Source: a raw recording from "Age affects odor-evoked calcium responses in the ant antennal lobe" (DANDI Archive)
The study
The authors image odour-evoked calcium signals in the antennal lobe of living clonal raider ants (Ooceraea biroi) and ask whether odour coding differs between young, nurse-like ants (about two weeks old) and older, forager-like ants (about two months old). Ants received five general odorants, two alarm pheromones or paraffin oil solvent; odours were at 3% or 48%.

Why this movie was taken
It is one recording of that collection, not chosen for its content: a 61-day-old worker given 48% ethanol, a general odorant, triggered from 2.4 to 7.4 s. Orco-positive olfactory sensory axons in the glomeruli express GCaMP6s (brighter when calcium rises). Two-photon, right antennal lobe; up is lateral, right anterior. Top row: mean of 4 planes 25-70 µm deep; bottom: 4 planes 85-130 µm deep. Left: fluorescence. Right: change from the first 3 volumes (dark grey none, brighter a rise, black a fall). 40 volumes, 1.21 s apart, 0 to 47.18 s; 0.385 µm per pixel. Only 8 of 33 planes are used, so some glomeruli are missed. Planes are aligned in x and y only; depth shifts can cause flicker or mottling, and bleaching slow dimming.

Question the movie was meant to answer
Does calcium in the glomeruli change around the ethanol stimulus in this older ant, and if so where and when?

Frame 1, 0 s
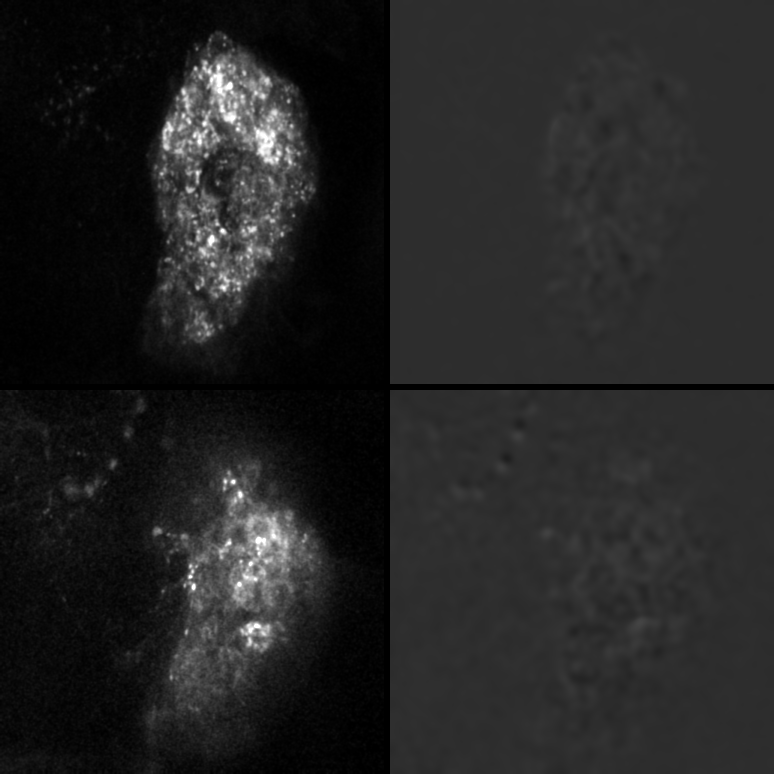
The olfactory sensory axons are at rest in this antennal lobe, 2.4 s before the ethanol trigger. Each of these neurons runs from the antenna into the lobe, where, as known from other insects, axons sharing a receptor converge on one glomerulus. Orco is the co-receptor that most odorant receptors need to form an ion channel. When an odour opens those channels the neuron fires, calcium enters its terminals and drives transmitter release onto projection neurons and local interneurons, which are unlabelled here. GCaMP6s therefore reports the input to the lobe, not its output.

Dense, punctate terminals fill the superficial neuropil around a dim central pocket, probably a region with few labelled axons. Deeper down, the labelling is patchier, with one compact bright glomerulus in the medial half and beaded processes just posterior to the lobe. This brightness may reflect axon density, GCaMP level or resting calcium, so a bright glomerulus is not necessarily an active one. The change maps show only faint mottling, as expected since this volume is part of its own baseline.

Concentrated ethanol now tests which glomeruli an older, forager-aged worker recruits, and whether their calcium follows the stimulus or outlasts it.

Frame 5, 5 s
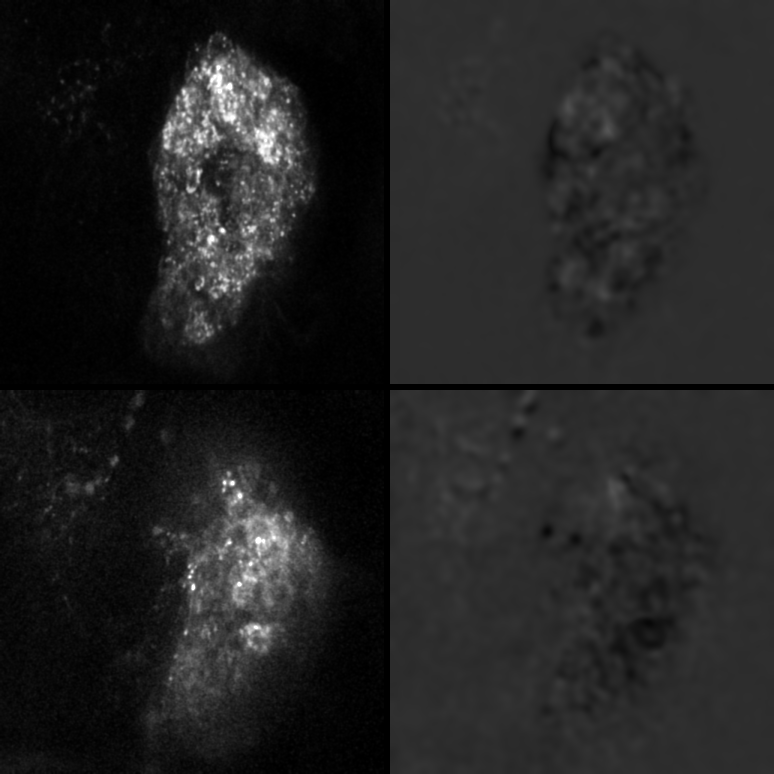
The sensory axons show only small, scattered rises 2.4 s after the ethanol trigger. In the superficial neuropil a broad lateral patch gains about 10-20%, with weaker spots medially. In the deep neuropil the cluster of bright puncta at the lateral tip gains a similar amount. These could be the start of glomerular activation, but dark margins beside the superficial patch suggest displacement, as if its terminals had shifted sideways or in depth. A true response should grow within fixed glomerular outlines and recover after the odour ends.

Meanwhile GCaMP6s signal falls gradually in the deep neuropil, by roughly 12% in and around the compact bright glomerulus. If real, the fall could mean that ethanol is silencing neurons with a high resting firing rate, since some odorants inhibit insect receptor neurons.

A slight depth shift of the brain seems more likely. The fall was already faintly present at the trigger, before odour could have had much effect, and has deepened steadily. Isolated beads just posterior to the lobe fade too, and the lateral beaded process shows paired rises and falls, as when a structure moves.

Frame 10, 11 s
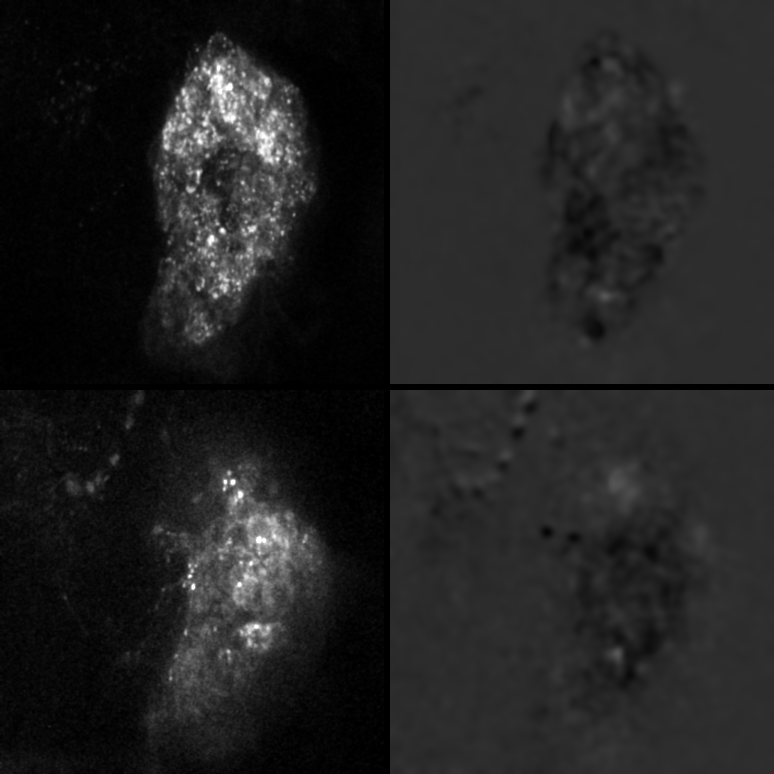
The sensory axons now offer two candidates for an ethanol response. One is a glomerulus-sized patch at the deep lateral tip, where GCaMP6s strengthens by 6 s and stays about 15-25% up at 11 s, 3.5 s after the odour trigger ended. The other is the superficial lateral patch, which peaks at about 6-8 s and fades by 11 s, a course closer to the pulse. If this is calcium, its outlasting the pulse is no objection: receptor neuron axons in flies also show responses that follow or outlast an odour (PMC5960692), and in an alarm-pheromone recording of this ant a deep glomerulus rose from about 8 s and stayed 40-50% up from 10 to 18 s.

Neither is secure. A second ethanol recording of this ant shows only a trace of the superficial rise, and its deep tip brightens already at the trigger. Two punctum-sized spots also appear here, one beside the compact bright glomerulus from 6-7 s and one near the medial tip of the superficial neuropil, about 45% up at 8.5 s. Both coincide with newly visible terminals, and the compact glomerulus has changed shape, so a depth shift may be bringing different axons into view. The broad deep fall spreads into the core, and a similar fall develops in the posterior superficial neuropil, making selective inhibition of one glomerulus less likely.

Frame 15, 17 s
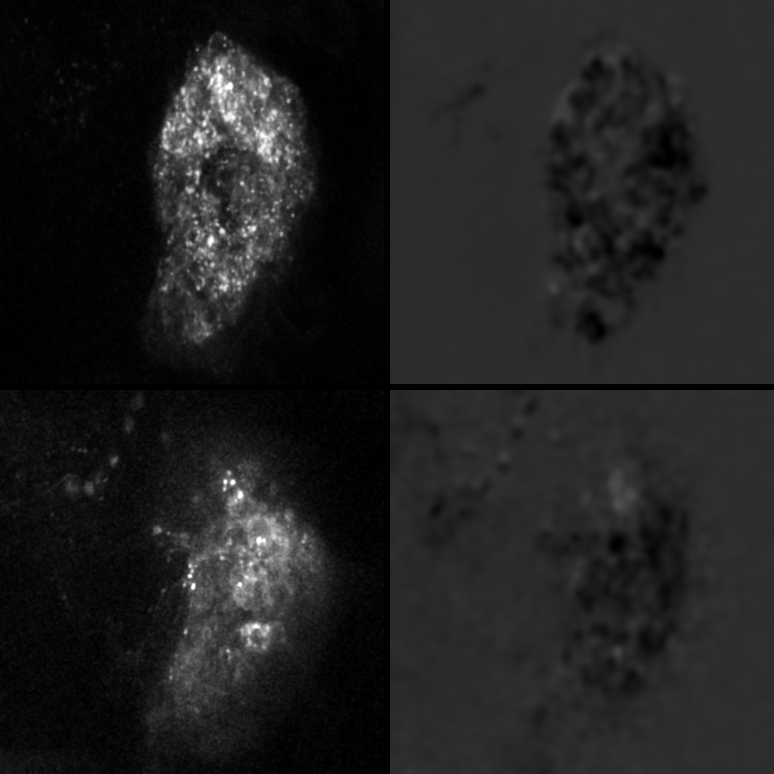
Both candidates for an ethanol response now look weaker. The raised GCaMP6s at the deep lateral tip nearly vanishes by 12 s, then partly returns by 16-17 s, with no second odour pulse. The small spot beside the compact bright glomerulus drops out at the same moment, just as that glomerulus's own fall deepens again. Calcium should decay smoothly as terminals pump it out, and GCaMP6s reports slowly, so this joint loss and return fits a brain bobbing in depth better than sensory axons switching off and on. A small calcium rise underneath cannot be excluded. The superficial lateral patch has faded to baseline by 12 s and does not return, which would suit a brief response but was never strong.

Elsewhere in the superficial axons GCaMP6s falls more widely, reaching the anterior side and, by 17 s, most of the neuropil. One glomerulus-sized fall at the medial tip persists and strengthens. The bright spot beside it is lost abruptly at 16 s, again suggesting displacement. Nearly 10 s after the odour ended, the lobe is about 9% below baseline. The same ant's lobe dims at least as much in its alarm-pheromone recording, so bleaching and depth drift explain this better than lasting inhibition of receptor neurons by ethanol.

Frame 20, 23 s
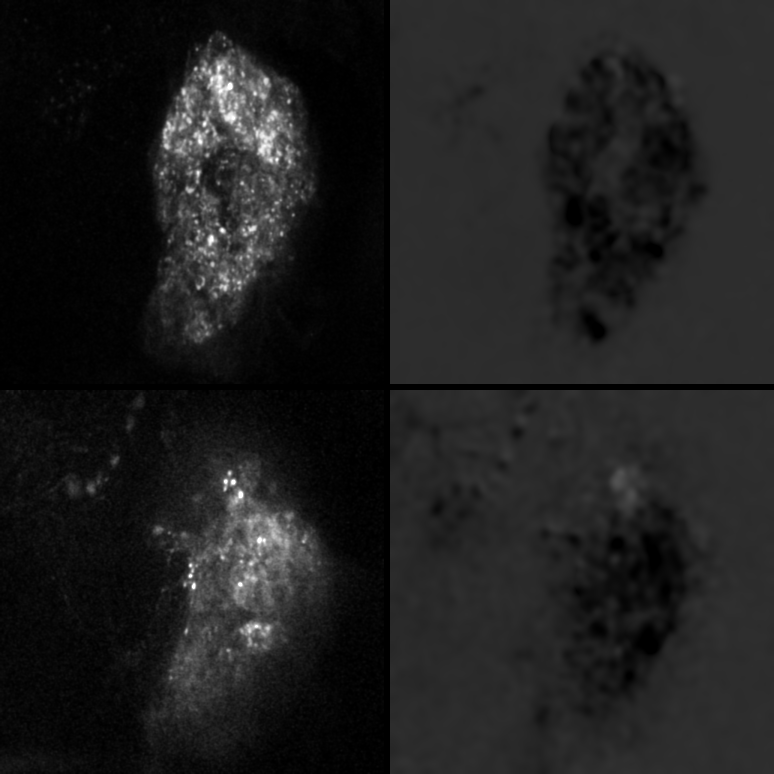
The deep axons show two opposite trends, neither tied closely to the ethanol pulse, which ended nearly 16 s ago. GCaMP6s at the lateral tip stays raised in every volume, holding at about 20% at its peak, so this patch is steadier than its dropout at 12 s suggested. Its persistence alone does not rule out calcium, because the glomerulus that responded to alarm pheromone in this ant was also still raised at this stage, though already declining. A plateau that follows a dropout is harder to explain by lingering ethanol. The gain sits in the bright puncta already present at the tip and the terminals beside them, so no separate glomerulus has clearly arrived; the same terminals may simply lie closer to the sampled depth.

Meanwhile the fall deepens across the deep core, most along the anterior side and at the compact bright glomerulus, whose medial arc dims more than the rest of its ring. Bleaching probably contributes, but the uneven loss also points to slow movement in depth. The small spot beside that glomerulus fades out, which weakens it further as a response.

The superficial axons stay below baseline, with the medial-tip fall persisting and a posterior one strengthening from 22 s. No new activation appears there.

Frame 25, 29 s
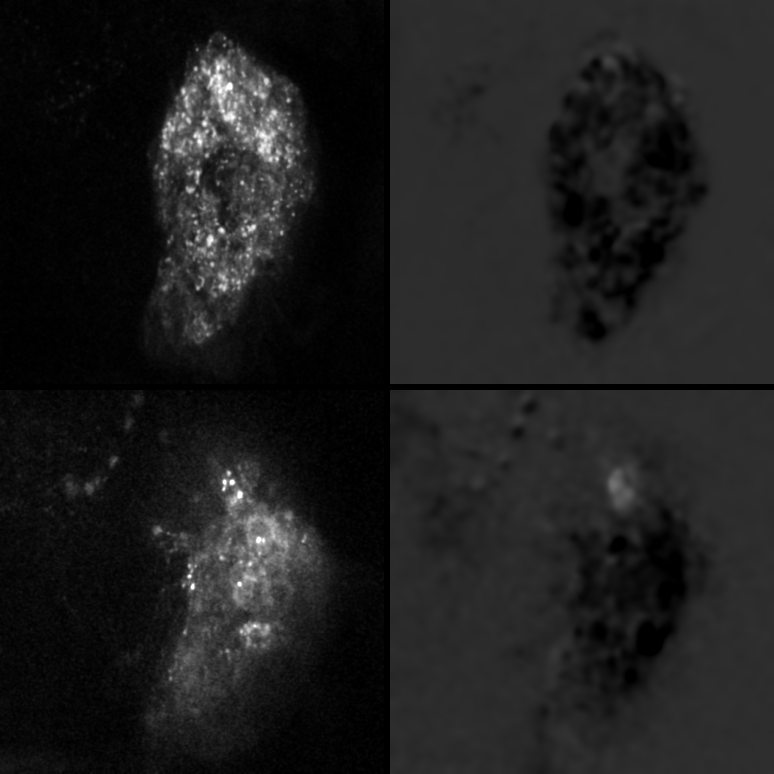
The deep lateral-tip axons gain GCaMP6s signal again from about 24 s, and the patch is at its strongest so far at 28-29 s, about 21 s after the ethanol trigger ended. Odour responses in this ant can peak several seconds after the pulse, as the one to alarm pheromone did at about 11-18 s, but that deep glomerulus was almost back to baseline by now. A rise that is still growing therefore fits terminals moving toward the sampled depth better than an ethanol response, although late or spontaneous firing in one receptor class remains possible.

Other evidence for movement is modest. The fall in the beaded processes posterior to the lobe partly recovers, which bleaching alone cannot explain. Yet the ring-like glomerular outlines in the lateral deep neuropil keep the same contrast as before, so any change in depth is probably small compared with a glomerulus.

The superficial axons dim until about 25 s and then hold steady at some 16% below baseline, while focal falls stand out more along the anterior, posterior and medial sides. A loss that stops and starts is unlike pure bleaching and probably combines it with drift. No superficial glomerulus activates.

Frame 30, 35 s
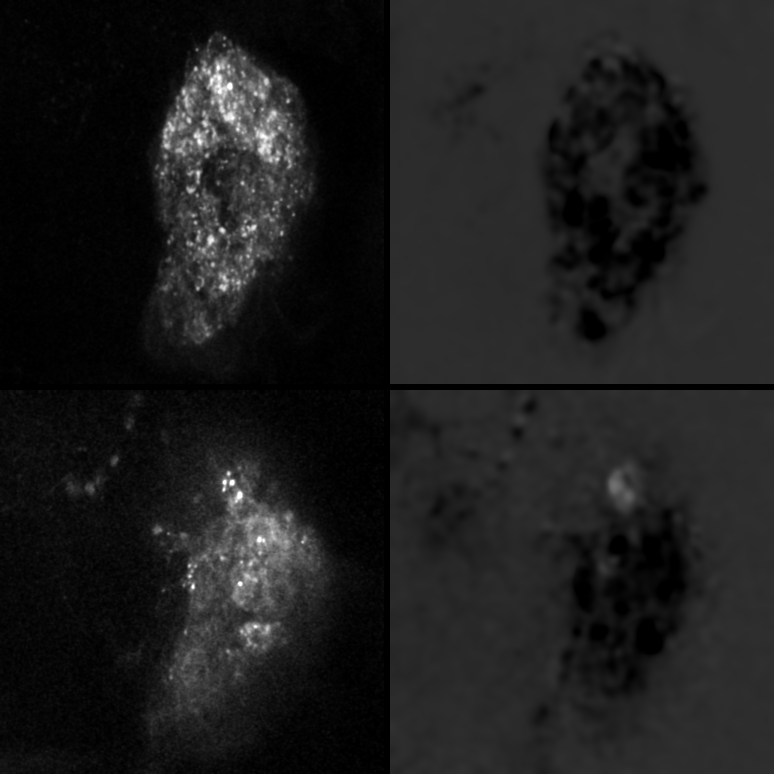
The lateral-tip axons no longer gain GCaMP6s signal steadily. The patch weakens slightly around 31-33 s, recovers at 34 s and stays clearly raised at 35 s, nearly 28 s after the ethanol trigger ended. Such a plateau could mean sustained firing in one receptor class, since a superficial site that rose to alarm pheromone in this ant also stayed up for tens of seconds. That rise, however, was strong and held without dropping out, whereas this patch has already come and gone once. It now has a darker notch, so parts of the glomerulus are changing unequally, which fits a slightly different level of its terminals entering the planes better than a uniform calcium rise.

In the deep core, the fall becomes more fragmented, with round losses separated by less affected tissue and a stronger loss along the posterior side from 33 s. A faint rise appears beside one of them at 34-35 s, probably displacement. The glomerular rings of the lateral deep neuropil keep their outlines throughout, so the movement involved must be small.

The superficial axons lose more signal near the posterior and central neuropil, with no sign of recovery or new activation.

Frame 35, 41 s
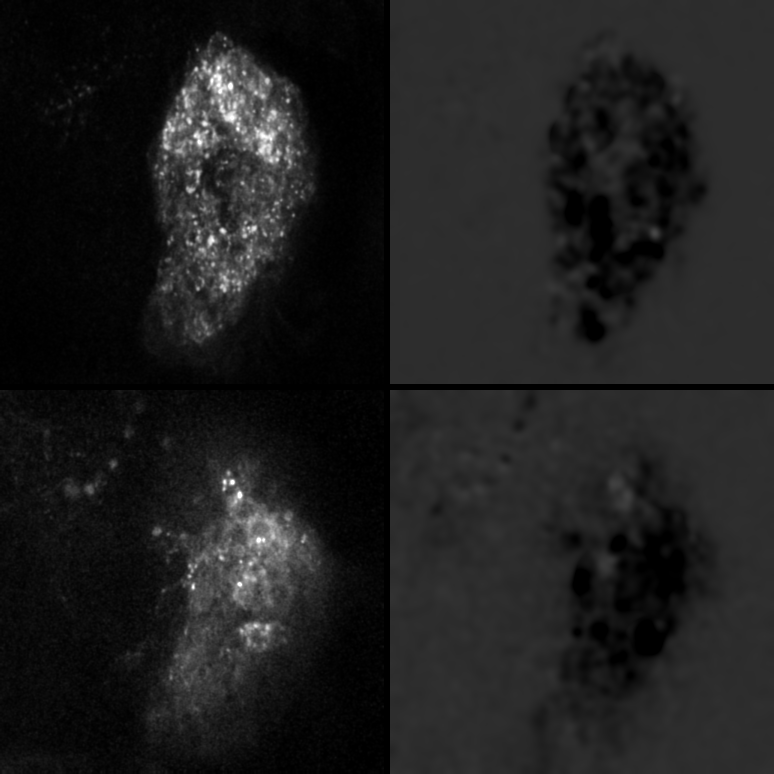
The lateral-tip axons lose most of their raised GCaMP6s signal between 38 and 41 s, after holding a strong patch until 38 s. A fall over about 3 s could be calcium being cleared as firing stops, but it begins some 31 s after the ethanol trigger ended and other axons change with it. Fine beads posterior to the superficial lobe reappear at 40-41 s, erasing their earlier fall, and the deep posterior processes also move back toward baseline. Such a joint return, rises and falls together, suggests the brain is settling nearer its starting depth, perhaps moved by the ant's muscles or haemolymph pressure. The patch was therefore probably mostly terminals shifting through the planes.

One superficial punctum between the central pocket and the anterior-medial edge brightens abruptly at 36-38 s, by about 70%, and is still up at 41 s. It could be a spontaneously active terminal or a bouton moved into a plane; it comes far too late to be a simple response to the pulse.

The superficial axons as a whole recover about 3% of baseline out of a 19% loss, so a little of that loss was reversible and the rest probably is bleaching. The deep core stays low, most strongly at its anterior side and around the compact glomerulus; bleaching, remaining displacement or lasting inhibition cannot be separated there.

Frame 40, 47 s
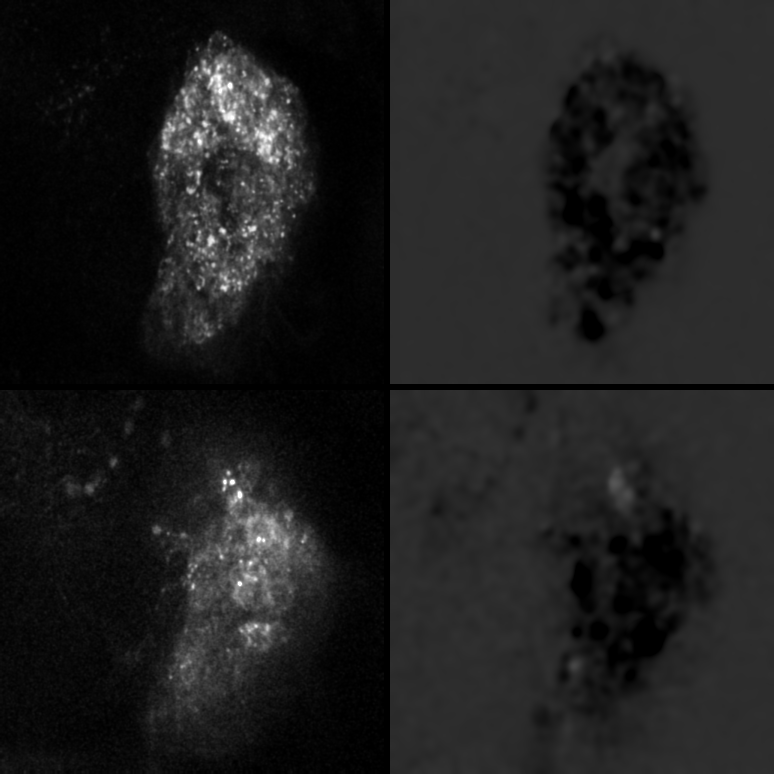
The lateral-tip axons regain raised GCaMP6s signal with no second odour pulse. The patch is weakest at 42 s, then strengthens from 45 to 47 s, nearly 40 s after the ethanol trigger ended. As it returns, the beads posterior to the lobe fade again and the superficial axons dim slightly, while the deep core hardly changes. From 12 s onward the tip has risen when these beads faded and fallen when they returned, and most of those processes lie outside the glomeruli. That opposition favours renewed depth movement over one receptor class firing afresh, so the settling at 41 s was only temporary. The superficial punctum that lit up at 36-38 s is fading but still visible. A small rise in the posterior-medial deep neuropil appears only at 47 s and cannot be judged.

Overall, these axons show no secure ethanol response. The superficial lateral patch and the deep lateral tip both rose around the pulse, so small early calcium signals could be hidden there, but the first was weak and the tip's later course ignores the stimulus. Ethanol could still activate glomeruli outside these planes, or neurons lacking Orco, which are unlabelled; one trial cannot show that this older ant fails to detect it.

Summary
Odours open receptor–Orco channels in antennal sensory neurons, whose axons carry the resulting firing into the antennal lobe. Calcium entering their terminals drives transmitter release, so GCaMP6s reports the lobe's input. At 0 s these axons rest, densely punctate superficially and patchier in the deep neuropil. During the ethanol pulse (2.4-7.4 s) no glomerulus brightens strongly. A superficial lateral patch rises by 15-25%, peaks at about 6-8 s and is gone by 12 s. A patch at the deep lateral tip rises faintly by 5 s and more by 6-11 s, drops out at 12 s, returns by 16-17 s and strengthens to 28-29 s. It stays high until 38 s, fades by 42 s and returns at 45-47 s. Meanwhile signal falls in the deep core from about 5 s and through most superficial neuropil by 17 s, ending 17-18% below baseline after a brief partial recovery near 40 s. The tip's reversals, opposite to those of beads outside the lobe, fit small brain movements in depth. The general loss is probably mostly bleaching: the same ant's lobe dims at least as much with alarm pheromone, so it is not specific to ethanol.

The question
The movie answers this only partly. GCaMP6s signal changes, but I see no secure calcium response to ethanol. The superficial lateral patch has the timing closest to the pulse (5-10 s), but it is weak, sits beside a dark margin, and reaches only about 5% in a second ethanol recording of this ant. The deep lateral tip is larger and its onset (5-11 s) overlaps the pulse, yet it is stronger at 29-38 s and returns by 47 s without a second pulse. In the second ethanol recording the tip region also brightens, but from the trigger itself and at a somewhat different place; with alarm pheromone it falls instead. A small ethanol signal could be hidden at either site. A clear response can be seen in this ant: alarm pheromone raises one deep glomerulus by 40-50% from about 8 s, and nothing that strong and glomerulus-sized appears here. Unsampled planes, Orco-negative neurons and so few trials prevent concluding that this older ant cannot detect ethanol.

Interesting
1. The deep lateral tip waxes and wanes over tens of seconds. This could be spontaneous or prolonged firing in one receptor class, but movement is more likely (low confidence in firing). Solvent-only trials with a calcium-insensitive red marker in the same axons and full three-dimensional alignment would separate them.

2. Single superficial puncta change alone: one near the medial tip is up about 45% at 8.5 s and lost by 16 s, another jumps about 70% at 36-38 s, long after the odour. They may be individual boutons firing spontaneously or moving through a plane (uncertain). Faster imaging of a continuous stack around each would tell.

3. By 35-47 s the deep core has round, separate losses rather than even dimming. Some glomeruli may have high resting calcium that is suppressed, or may bleach or shift differently (uncertain). Comparing ethanol, solvent and no-odour trials, with antennal recordings of firing, would test this.

4. Beaded processes lie posterior to the lobe, and some beads fade and reappear. The labelling is clear, but their identity is not: they could be stray sensory axons, other GCaMP-expressing neurites or autofluorescent tissue. Their changes probably reflect movement. Imaging unlabelled ants, then staining for GCaMP, Orco and synaptic proteins, with tracing from the antennal nerve, would identify them.

